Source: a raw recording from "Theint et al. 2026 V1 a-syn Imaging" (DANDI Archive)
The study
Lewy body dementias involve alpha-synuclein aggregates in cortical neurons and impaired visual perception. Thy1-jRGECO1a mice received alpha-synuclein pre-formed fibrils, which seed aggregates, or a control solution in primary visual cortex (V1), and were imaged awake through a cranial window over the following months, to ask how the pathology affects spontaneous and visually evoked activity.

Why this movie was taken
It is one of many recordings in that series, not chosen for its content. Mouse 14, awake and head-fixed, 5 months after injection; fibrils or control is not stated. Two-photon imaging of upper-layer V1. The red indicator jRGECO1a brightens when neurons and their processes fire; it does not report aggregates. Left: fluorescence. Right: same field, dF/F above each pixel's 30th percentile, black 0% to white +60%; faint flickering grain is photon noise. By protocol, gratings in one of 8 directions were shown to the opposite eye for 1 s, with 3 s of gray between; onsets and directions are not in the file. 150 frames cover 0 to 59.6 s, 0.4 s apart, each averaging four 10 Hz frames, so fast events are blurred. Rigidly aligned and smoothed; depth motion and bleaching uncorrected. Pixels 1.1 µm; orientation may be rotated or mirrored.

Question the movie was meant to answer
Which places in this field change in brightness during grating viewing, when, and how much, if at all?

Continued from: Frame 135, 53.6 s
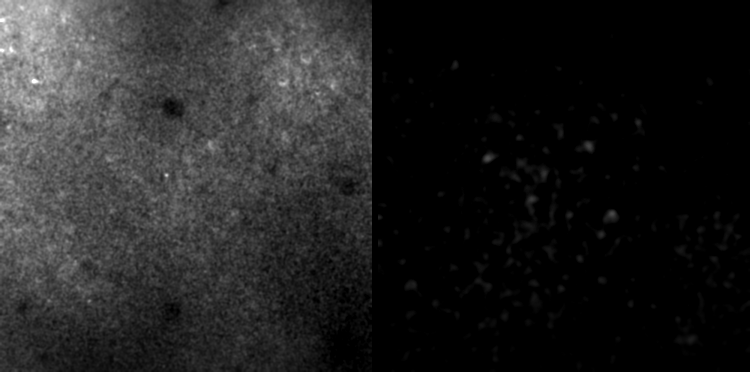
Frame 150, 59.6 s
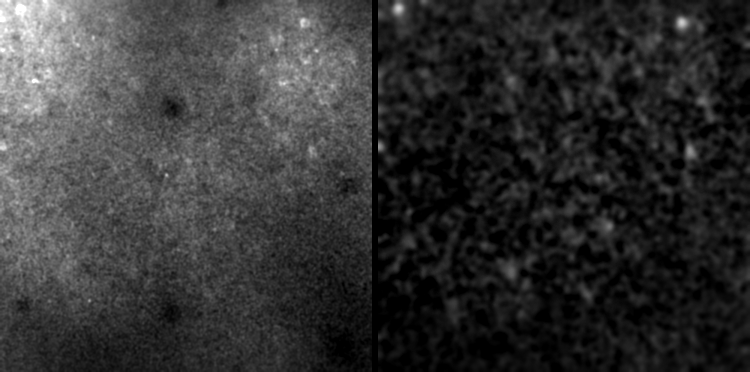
The neuron between the central speck and the nearer edge probably fires again. It is quiet from 54.4 to 56.4 s, rises to about 30% at 56.8 s while the mesh is low, and is nearly gone by 57.6 s. This second, weaker rise about 4 s after the main one copies its earlier pair at 21.2 and 24.8 s, as expected if two successive directions drive it.

Axons and dendrites recover broadly by 54.4 s, fall silent at 56.4 s and rise modestly again by 57.2 s, probably mixing calcium entry with depth movement. A soma between the upper vessel gap and the ring cluster, also active near 43 s, rises at 58.4 s, peaks near the limit at 58.8 s and is gone by 59.6 s. Then a soma at the cluster's upper edge and another at the far upper corner brighten, already rising at 59.2 s, and a spot deeper than the cluster rises weakly. All three were raised at 27.6 s, again 32 s earlier.

Over the minute, scattered somata give brief rises, and several return at the same place after 32 s. Visual drive by a repeating sequence of directions is therefore the best explanation for those cells, although stimulus times would be needed to prove it.

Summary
Pyramidal neurons in upper-layer V1 admit calcium when they spike, brightening jRGECO1a in their somata; the surrounding mesh of axons and dendrites pools many cells' signals. Over the minute, brief rises appeared in scattered somata, and several returned in the same place 32 s later, the time for eight directions at 4 s each. A soma beside the ring-shaped cluster was at the display limit at 0.0 and 32.0 s, and a neighbour at 3.6 and 35.6–36.0 s. Another cluster soma rose at 8.0 and 40.0 s, an upper-edge soma and an opposite-edge soma at about 12.0 and 43.2–44.0 s, a soma near the central speck at 21.2 and 52.8 s (weakly again 4 s later each time), and a corner soma at 27.2–28.0 and 59.6 s. Others did not repeat, such as the edge soma at 48.8 s. The mesh rose together, notably at 0.0, 8.0, 11.6, 24.4 and 43.2–44.4 s, and sank to or below baseline, as at 16.8 and 28.8 s. Fine structures changed somewhat with these swings, so depth movement probably contributed. No lasting change in activity was evident.

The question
The movie answers this largely, by inference. Selected somata, mainly in and near the ring cluster and along the opposite edge, reach up to +60% or more (the display limit) for about 0.4–1.2 s; the mesh shows weaker, field-wide rises of up to about 19%. The same cells tend to light up again after 32 s, whereas repeats at other intervals are rare, and two recordings of the same mouse before a black screen show no such recurrence. The likeliest reading is direction-selective responses to gratings shown in a fixed order. The clearest pairs are 0.0/32.0, 3.6/35.6, 12.0/44.0 and 21.2/52.8 s; 28.8 s shows a near-silent contrast. Only two cycles fit in the clip, onsets and directions are not in the file, and fibril effects cannot be judged.

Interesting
1. Neighbouring cluster somata prefer different points in the 32 s sequence (near 0, 4 and 8 s), and the 0.0 s soma also fired at 8.0 s. They probably prefer different directions, some more narrowly than others. I am confident of the repeats, less so of the tuning. Stimulus records and more cycles would test it.

2. The mesh also partly follows the 4 s and 32 s rhythm, yet some rises fall outside it and fine structures change with it. Visual input, arousal and brain movement may mix. Recording running and pupil size, with a calcium-insensitive marker for depth, would separate them.

3. A few compact specks, including the central one, recur in the same places and do not flash like the somata. They could be indicator accumulated in lysosomes, as reported for jRGECO1a [PMC4846379, PMC6181368], or autofluorescent lipofuscin. This identity is a guess. Spectral imaging and later staining for lysosomes, compared between fibril and control mice, would test it.

